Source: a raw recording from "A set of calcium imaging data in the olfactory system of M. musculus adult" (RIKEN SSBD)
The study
The authors use in vivo two-photon GCaMP imaging in adult mice, from sensory neurons to mitral/tufted (M/T) cells, to compare activity during nasal airflow and during odors at several dilutions.

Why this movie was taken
It is one trial of a concentration series (octylamine and 'Pna', probably phenethylamine) in a living, tracheotomized mouse. It is a blank trial, with no odor (inferred from the file name). M/T cells of the olfactory bulb carry the calcium sensor GCaMP3 (brighter when calcium rises); that these are dendrites in glomeruli is inferred. Artificial sniffing, one cycle per 0.6 s (inferred). No stimulus or breathing trace exists; odor onset in the odor trials, about 55 s, is inferred. Both panels show the same 509 x 24 µm strip, 0.66 µm per displayed pixel (enlarged 3x). Top: fluorescence, gray. Bottom: dF/F against the mean of 48-53 s, 4 µm blur: black no change, red +30%, yellow +80%, white +150% or more, blue -25%, cyan -50%. 207 frames, 0.106 s apart, each the mean of 3 scans, cover 48.0-69.8 s of a 73 s recording. No motion or bleaching correction; detector offset not subtracted.

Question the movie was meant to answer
Without odor, does M/T fluorescence in this strip change over time or with the sniff cycle, and if so where?

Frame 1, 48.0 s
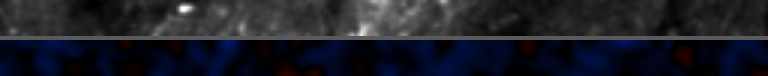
Mitral and tufted (M/T) cells, the output neurons of the olfactory bulb, are near rest here, with no glomerulus-sized patch of raised calcium. Each normally sends an apical tuft into one glomerulus, where axons of sensory neurons sharing one odorant receptor release glutamate onto it. Periglomerular and granule cells shape the output by inhibition. Depolarization and spiking let calcium in, and GCaMP3 brightens, though its decay over hundreds of milliseconds would blunt a 0.6 s rhythm.

Because the mouse breathes through its trachea, artificial sniffing can drive nasal air independently. In other work, some sensory neurons respond to airflow pressure as well as to odor, so this apparently odorless trial asks what air and ongoing circuit activity alone evoke.

The strip is long enough to cross several glomeruli. Fine bright processes, densest near its middle, are probably M/T dendrites; their resting brightness reflects sensor amount and tissue density as well as calcium. One compact, very bright spot could be a soma, a thick dendrite or a sensor-filled cell. Most of the neuropil lies slightly below its 48–53 s mean, with a few weak, scattered patches above it, which fits photon noise or small fluctuations. One frame cannot reveal sniff locking.

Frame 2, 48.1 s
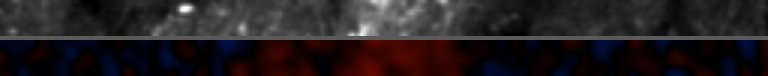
M/T dendrites around the middle of the strip have probably just taken in calcium together: their GCaMP3 signal goes from slightly below its mean to roughly 10% above it within one 0.1 s frame. The rise spans about 150 µm, while tissue on either side keeps only a weak, patchy mix of small gains and losses. Such spatial coherence is hard to explain by photon noise. The dendrites keep their lateral positions, which argues against sideways movement, although a small shift in depth could still mimic the change.

Mouse glomeruli are typically 50–100 µm across, so the active zone may cover one large glomerulus or two neighbors; a weaker stretch inside it hints at two. Within a glomerulus, shared sensory input and electrical and glutamatergic coupling can synchronize sister M/T cells. With no odor, nasal airflow could be the drive, but so could spontaneous circuit activity. Sniff locking would require this rise to return about every 0.6 s.

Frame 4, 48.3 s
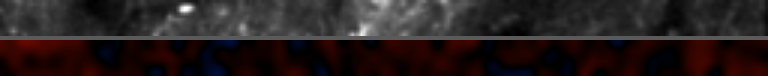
The raised signal in the central M/T dendrites is brief: it holds at roughly 10% above the mean through 48.2 s, then falls to about 3% by 48.3 s. Meanwhile, tissue toward both ends of the strip goes from mixed to weakly raised at 48.2 s and largely stays there, so the center led and the flanks followed about one frame later.

Staggered activation of several glomeruli by one air pulse could give this order, since in other work glomeruli differ in their timing within a sniff. GCaMP3 should blunt so quick a fall, but if tonic firing keeps resting calcium high, a short pause could let the signal drop. The flank rise is not confined to one glomerulus-sized patch, which leaves room for brain pulsation in depth. Against that, the compact bright spot, which a change of focus should dim or brighten, stays within about 2.5% of its mean. A return every 0.6 s in the same place would favor sniff-driven activity, though sniff-linked movement could also repeat.

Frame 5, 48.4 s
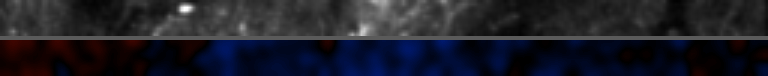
The M/T dendrites of the middle and much of the strip beyond lose GCaMP3 signal together, passing from about 3% above their mean to roughly 6% below it in 0.1 s. Only the tissue at one end, about 100 µm long and on the side of the compact bright spot, stays raised; the opposite end is near its mean.

The dendrites could be pausing between bursts, as sensory drive wanes or as periglomerular and granule cells inhibit tonically active M/T cells. In other work, M/T cells burst and are then inhibited within each breath even without odor (PMC5179112). The end that stays raised would then be a slower region of the same rhythm. A loss across several hundred micrometers ignores the scale of single glomeruli, so a small movement in depth may add to it, but the bright spot does not dim with the dendrites.

The center has now gone from below its mean to above and back in about 0.4 s. That is most of one 0.6 s sniff rather than a whole one, and one swing sets no rhythm.

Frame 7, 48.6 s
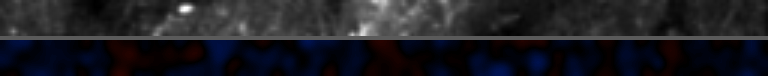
The M/T dendrites return almost to their baseline mean: the central drop in GCaMP3 signal deepens to roughly 10% at 48.5 s, then disappears by 48.6 s, leaving weak, scattered gains and losses. The end on the side of the compact bright spot loses its raised signal only at 48.5 s, so it lags the center by about a frame on the fall, as the flanks did on the rise.

Renewed calcium entry could lift the signal this fast, and the preceding loss fits a pause in tonic firing. The lag would then mean that different glomeruli are driven at different phases of the same sniff. A tilted or wavelike depth movement could give a lag too, though the bright spot stays within about 1% of its mean through the dip and the recovery.

The center first rose above its mean just after 48.0 s and is returning to it nearly 0.6 s later, which is one sniff period. One cycle cannot establish sniff locking, and sniff-linked movement could produce the same interval.

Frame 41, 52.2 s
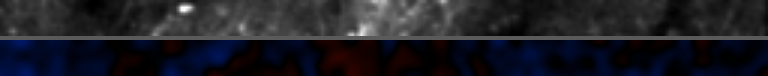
The M/T dendrites have not settled at a new calcium level over these 3.6 s; they repeat the same swing in the same place once every 0.6 s without missing a cycle. The central dendrites crest at 7–9% above their mean and sink to about 8–11% below it each time, most recently cresting at 51.7–51.8 s, reaching their trough at 52.1 s and passing their mean again at 52.2 s. The flanks again crest slightly later, around 51.8–51.9 s.

Six regular periods in a row make sniff locking the best reading, though without an airflow trace it stays unproven. In other work, airflow alone can drive sensory neurons mechanically and set a breath-coupled rhythm in M/T cells (PMC5179112), with phases that differ between glomeruli; a leading center and lagging flanks fit. Movement in depth linked to the sniff could add a little, but the compact bright spot hardly cycles.

Two events ride on the rhythm. A narrow process near the bright spot, about 15 µm wide, crests roughly 10% above its mean in two cycles, at 50.0 and 50.5 s. On the other side, a stretch about 90 µm long crests at 7% in one cycle at 50.6 s, twice its usual size. Such local, single-cycle gains look like spontaneous activity in separate glomeruli.

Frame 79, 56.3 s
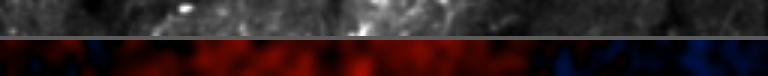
M/T dendrites in two neighboring zones now take in far more calcium than in earlier cycles. The change starts one cycle before the large one: the central zone crests at 18% above its mean at 55.4 s, twice its usual height, and no longer falls below the mean afterward. It then reaches 20% at 55.8 s and about 30% by 55.9 s, and drops only to 10% by 56.3 s, so the trough has lifted too.

The zones, each 80–90 µm long, are separated by a narrow, weaker gap, which strengthens the two-glomerulus reading. The central one leads and responds more; its neighbor joins fully at 55.8–55.9 s. At 55.3–55.4 s a third patch, the end farthest from the bright spot, also rises about 10%, for one cycle only. Such sharp borders, with the tissue between barely changing, argue for calcium over movement.

The crests keep the 0.6 s timing, so each sniff probably brings stronger sensory input. In odor trials on this strip the signal first climbs at 55.0–55.4 s, and here it does so at about 55.3 s, so the switching of the odor line is the likely trigger. It could act through a change in airflow or through traces of odor. A coincident spontaneous event is less likely.

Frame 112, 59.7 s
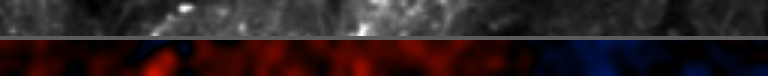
M/T dendrites in the two neighboring zones are losing the extra calcium gradually, more than three seconds after it appeared, so the large cycle was not an isolated burst. The central crests are highest at 56.6 s, about 35% above the mean, and shrink to 29% by 58.4 s and 21–22% by 59.0–59.5 s. The troughs sink from about 10% to 3% at 59.2 s, and the signal is back to about 9% by 59.7 s. The swing within each cycle, some 20%, is close to that before the response, so most of the change is a lifted floor that is now sinking.

The peak comes 3.6 s, or six sniff periods, after that of 55.9 s, and the center still leads its neighbor slightly, which supports stable sniff locking. Stronger sensory drive each sniff plus slow GCaMP3 decay could hold the floor up, and adaptation of that drive could let it sink. In other work, glutamate input to M/T dendrites often adapts over successive inhalations of odor (PMC8059884). The stretch beyond the center, away from the bright spot, keeps cycling around its mean, arguing against uniform brightening.

Beside the bright spot, an oblique process is raised by about 12% on average and swings with each sniff. The spot itself stays in place, so the process is probably a dendrite responding along with the neighboring zone.

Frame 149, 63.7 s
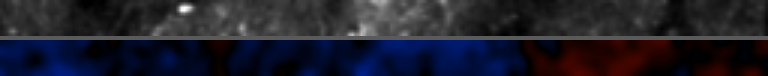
The M/T dendrites have lost the raised calcium level of 59 s, and the central zone has gone beyond recovery to below its original state. The loss is sudden: central crests still reach 21–22% above the mean at 60.2 and 60.8 s, only 10% at 61.2 s, and from 61.5 s the signal stays below the mean. By 62 s it swings between about –4 and –18%; the latest cycle peaks just under the mean at 63.1 s, sinks to –18% at 63.4 s and returns to –6% by 63.7 s. The rhythm survives with its timing unchanged.

The deepest loss fills a central stretch of roughly 100 µm with sharp edges, while the neighboring zone is only mildly lowered. In odor trials on this strip the clearest odor-driven signals collapse at 61.5–61.9 s, so the fall here probably marks the end of the same delivery period. In the phenethylamine trial the central zone also undershoots its baseline afterward. Withdrawn sensory input, adaptation or inhibition by periglomerular and granule cells could lower tonic firing. Other work found that suppressed M/T calcium is nearly always matched by less glutamate release onto them (PMC8059884), which favors reduced input.

The zone beyond the center, about 90 µm long, gains 10% for one cycle at 61.4 s, just as the center falls, then resumes its ordinary rhythm around its mean. Uniform bleaching or a general focus change would not do this.

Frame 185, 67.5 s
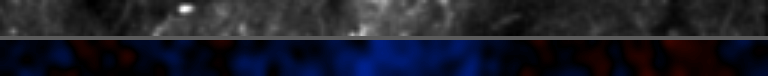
The M/T dendrites of the central zone stay at a lowered calcium level, recovering only slightly, while the rhythm continues on top of it. Crests rise from about 3% below the mean at 64.3 s to the mean itself at 65.6–66.7 s, then slip to –3% at 67.4 s; troughs ease from –19% at 64.1 s to –16% at 67.0 s. The signal is falling again, at –8%, by 67.5 s. Averaged over whole cycles the center sits about 8% below its starting level, against 11% below just after the fall, and each cycle again takes 0.6 s.

The slow loss is local. The zone beyond the center has the same cycle average as at the start, and the bright spot is down by only about 2%, so bleaching or a general drift in focus can explain little of it. The end beyond the bright spot is also about 5% lower. Lasting inhibition or reduced sensory drive could hold tonic firing down, with each sniff adding a similar increment.

The rest of the strip also dips within each cycle, at 67.0–67.1 s with the center or slightly later. A shared sniff could do that to many glomeruli, as could a small depth movement, but the bright spot and the dim tissue beside it barely cycle.

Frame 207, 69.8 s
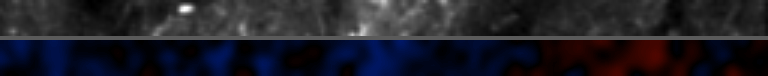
The M/T dendrites of the central zone finish with their calcium level still lowered and still cycling. GCaMP3 signal there falls from about 3% below its mean at 69.2 s to 18% below at 69.5 s, then climbs back to –3% by 69.7 s. The average level stays near –8%, so recovery has stalled about 8 s after the raised phase ended, and the crest falls four 0.6 s periods after that of 67.4 s.

The fall takes 0.3 s and the rise is slightly faster, as brief calcium entry followed by slower clearance would predict. Nearly the whole strip dips together at 69.5 s, which fits one airflow rhythm reaching many glomeruli; a small depth movement may contribute.

The zone beyond the center does something of its own. At 68.5–68.6 s it rises about 9% above its mean across some 90 µm with sharp borders, for one cycle, while the center stays slightly below its mean. This is probably a spontaneous burst in a separate glomerulus. Its rise of about 3% at 69.8 s, after the center has crested, is only the usual late crest of its sniff rhythm.

Without odor, then, the rhythm is spread along much of the strip, while the slow rise and fall are strongest in the central zone. Sniff-driven input, strengthened and then reduced, fits best; an airflow record would be needed to prove it.

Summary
M/T cells collect sensory input through dendritic tufts in glomeruli, while local interneurons restrain them. Here GCaMP3 signal in probable M/T dendrites rises and falls every 0.60 s throughout, strongest in a central zone about 90 µm long and slightly later on its flanks. Until about 55.2 s the center swings between roughly –10 and +9%.

At 55.3–55.4 s the central crest doubles to 18%. A neighboring zone joins fully by 55.9 s, and the central crest is largest at 56.6 s, about 35%. Central crests decline to about 21% by 59.0 s and hold there until 60.8 s, while the neighbor keeps declining. Near 61.5 s the center drops below its baseline within about one cycle. It then averages 11% below, easing to 8% below by 64–67 s, and stays there to 69.8 s.

Stronger sensory drive each sniff, adapting and then withdrawn, could explain this; inhibition may add to the later loss.

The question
Yes, fluorescence changes on both time scales without odor. The 0.6 s rhythm keeps its period for all 22 s and covers most of the strip, with cycle amplitudes (half the swing) near 9–10% in the center and 3–4% in most other zones. Tissue on the bright-spot side lags the center by about 0.1 s and the far side by about 0.05 s, and similar orders appear before odor in four odor trials. A constant period and phase make a heartbeat unlikely. Movement in depth is not excluded, but the compact bright spot cycles by only about 0.5% before 55 s, although it can brighten by 22–45% in octylamine trials, and no sniff-locked sideways shift stands out. In other work airflow alone can drive such rhythms (PMC5179112, PMC13116878).

The slow change is local: two neighboring zones brighten (55.3–61.4 s), with a weaker rise at the end beyond the bright spot, then mainly the center falls below baseline. The zone beyond the center keeps the same average throughout, which argues against bleaching or a general drift in focus.

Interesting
1. The response begins and ends with the usual odor period: odor-driven signals in other trials start at 55.0–55.4 s and, where clearest, collapse at 61.5–61.9 s. A valve-linked change in airflow or traces of odor could drive it. The end farthest from the bright spot answers octylamine most strongly, yet here rises only about 10% for one cycle, so simple octylamine carry-over fits poorly. The center, which follows airflow most strongly, responds most. I am fairly confident the trigger was external, less so about airflow. Test: repeat blanks with clean tubing, shifted valve times and no valve, recording airflow and odor.

2. The drop below baseline lasts at least 8 s. In the phenethylamine trial the same zone undershoots after its response, then largely recovers. In other work suppressed M/T calcium is nearly always matched by less glutamate input (PMC8059884), so withdrawn or adapted drive may suffice. Confidence is moderate. Test: image glutamate and calcium together, then block GABA receptors locally.

3. The zone beyond the center, about 90 µm long, fires on its own: it rises about 7, 10 and 9% for single cycles at 50.6, 61.4 and 68.5 s, against usual crests near 3%. In the strongest octylamine trial it responds alone after odor, so it is probably a separate glomerulus. The event at 61.4 s may reflect valve closure; the others look spontaneous. Confidence is moderate. Test: record longer without valves and map glomerular borders.

